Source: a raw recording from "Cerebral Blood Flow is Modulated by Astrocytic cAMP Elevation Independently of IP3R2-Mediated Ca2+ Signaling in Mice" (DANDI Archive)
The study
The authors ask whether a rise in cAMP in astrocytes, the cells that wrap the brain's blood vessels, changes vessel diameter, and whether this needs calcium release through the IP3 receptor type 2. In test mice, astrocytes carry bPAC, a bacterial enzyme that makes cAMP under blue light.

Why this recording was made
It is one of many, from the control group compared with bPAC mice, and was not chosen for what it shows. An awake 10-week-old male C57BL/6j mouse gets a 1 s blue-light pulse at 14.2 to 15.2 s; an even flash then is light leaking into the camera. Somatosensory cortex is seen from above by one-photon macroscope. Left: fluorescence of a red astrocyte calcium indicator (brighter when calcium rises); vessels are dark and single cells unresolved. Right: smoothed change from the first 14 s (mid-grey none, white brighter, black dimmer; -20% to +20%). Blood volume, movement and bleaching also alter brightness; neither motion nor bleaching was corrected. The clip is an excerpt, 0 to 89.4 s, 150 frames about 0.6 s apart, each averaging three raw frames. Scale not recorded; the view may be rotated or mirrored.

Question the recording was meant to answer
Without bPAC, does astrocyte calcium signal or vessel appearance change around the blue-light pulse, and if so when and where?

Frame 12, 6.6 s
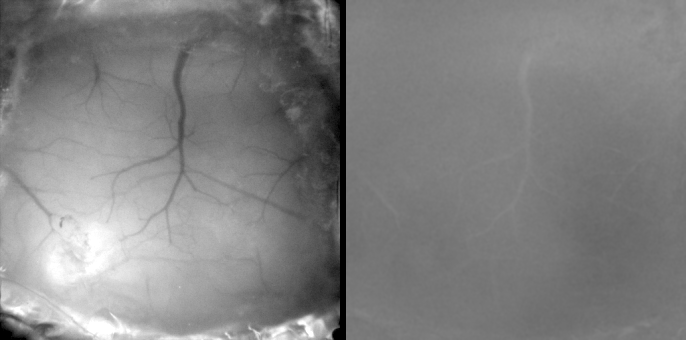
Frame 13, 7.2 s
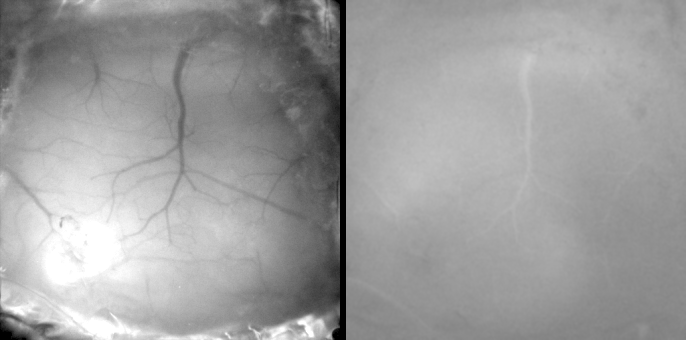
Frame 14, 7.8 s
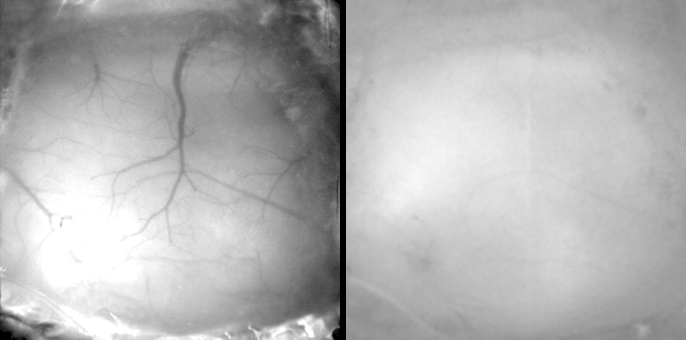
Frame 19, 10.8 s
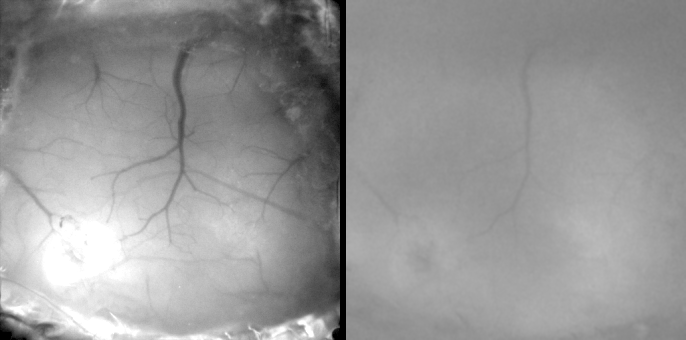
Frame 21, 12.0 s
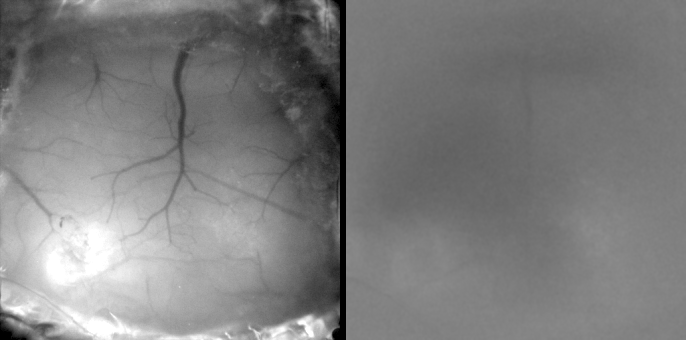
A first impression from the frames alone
Early trunk paling is about the same in every shared event, but the later filling is clear only after the two largest. At the start of each rise the trunk's contrast falls to about 11% (7.2, 25.2, 41.4, 57.0, 78.6 s), although the tissue rises range from about 8 to 27%. Later darkening reaches 14.0 and 13.6% after the two large events and 12.9% or less after the others. This suggests an all-or-none early loss of venous blood, such as pressure squeezing veins when the animal tenses, followed by a graded filling. In other mice, large draining veins lose haemoglobin at locomotion onset regardless of bout size (PMC11931294). The cause here is inference, because behaviour was not recorded and five events are few.

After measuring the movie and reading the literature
Large vein pales then darkens around brightening events
As each shared brightening begins in this awake mouse, a large surface vessel, probably a vein, briefly looks paler and often darker afterwards; the paling is real but whether it is equal in every event or grows with event size cannot be settled here, and a similar venous response to running is already published.

Tests that could not be run come first: no haemoglobin, behaviour or intracranial pressure was recorded, so the cause is untested, and the source paper could not be read. A test that came out against my first reading is that scaling of paling with event size does not hold outside the trunk.

What is seen is simple. At the start of each shared brightening the dark trunk, probably a vein, pales relative to nearby tissue: 5 of 5 events named by the reader, 7 of 7 examined here and 4 of 4 in the same mouse's second awake movie. Vessel-free lines barely change. The trunk then becomes darker than before in 4 of 5 events, not only after the two largest.

Is the paling the same each time? The reader compared absolute levels while the baseline drifted. From each event's own baseline, with a camera offset of about 1,550 units removed, trunk drops run from 1.3 to 3.5, far beyond noise. They correlate with event size (r = 0.82, n = 7), but less without the offset (0.62, p = 0.135), not significantly in the reader's five (0.65, p = 0.24), not in any of six smaller vessels, and with a reversed sign in a fixed window in the second movie. In another control mouse there is no relation. Neither all-or-none nor proportional paling is therefore established; the five events cannot carry the claim.

What does it mean? Astrocytes glowing above the vessel could dilute its darkness with no blood moving. Two modest results argue that this is not everything: the trunk narrows slightly in 6 of 7 and 4 of 4 events, and at 69.6 s in the second movie all six dark vessels pale while tissue brightness is flat, though that follows another event. At equal tissue brightness the trunk is paler on the rise than on the fall in all ten events of this mouse, but dilution plus late filling could do this too. I favour a brief loss of venous blood followed by filling, at about 65%. Averaging three frames cannot make a vessel-only dip that lasts seconds, but it can change its depth.

The nearest paper opened (PMC11931294) reports an early draining-vein haemoglobin loss at running onset that is independent of running size, then a rise that scales. What remains new is only a similar sequence with astrocyte-indicator events, seen cleanly in one mouse. The record is silent on it.

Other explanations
1. Optical dilution: superficial astrocytes or scattered light over the vessel brighten with or before deeper tissue, and slow filling gives the later overshoot. For: paling accompanies tissue rises, and dilution plus delayed filling would also give the hysteresis. Against: the dip at flat tissue brightness and slight narrowing, both modest. About 25% as main cause; it may contribute.
2. Motion or focus. For: tiny shifts at three onsets. Against: at most 0.12 px, and paling lasts several frames; a focus change would spare vessel-free lines, so those do not exclude it, but narrowing is opposite to blurring. About 7%.
3. Saturation: excluded for the trunk, whose fitted tissue level stays near 6,700 against a ceiling of 8,643.
Separate question, size: all-or-none paling (about 12%), paling that scales in this trunk (about 45%), or variable paling with no simple relation (about 43%). Own-baseline trunk drops vary far beyond noise, but scaling fails in 0.0-offset values, smaller vessels and another mouse.

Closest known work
PMC11931294 (opened), Eyre et al. 2025. Same: large draining veins over somatosensory cortex of awake mice lose haemoglobin at locomotion onset, then rise; the later rise correlates with locomotion size and the early loss does not. Differs: haemoglobin spectroscopy with measured locomotion, 2,343 events, 9-12-month mice including disease models; size there is locomotion, here tissue fluorescence. Left as new: only that a similar sequence accompanies astrocyte-indicator events in one young control mouse. Search openings only, not opened: PMC4181491 (dural vessels constrict in locomotion) and PMC8802326 (fidgeting drives haemodynamic signals).

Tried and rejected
My first draft concluded that paling grows with size; a check did not uphold this beyond the trunk, without the offset, or in a fixed window in the second movie, so it was withdrawn. Also rejected: absolute trough levels (drifting baseline); automatic peak picking (poor onsets, some events of negative size); the rec_16130005 control line; rec_16130048; flat dips at 31.8-32.4 s, which are an overshoot's tail. Several event definitions were tried and windows were set by hand after viewing, so all p values are descriptive. Control line 1 also correlates with event size (r = 0.97, drops of 0.11-0.25), which shows that a small optical size effect exists and that r alone is weak evidence. Averaging: each frame averages three raw frames (0.6 s), which can blunt a brief trough but cannot create a vessel-specific dip lasting several frames; it could make unequal troughs of equal ones, or the reverse. The picture is single-colour and two-dimensional, so light from above the vessel is mixed in, and 8-bit contrast and the unknown offset affect sizes. The 89 s excerpt limits the number of events.

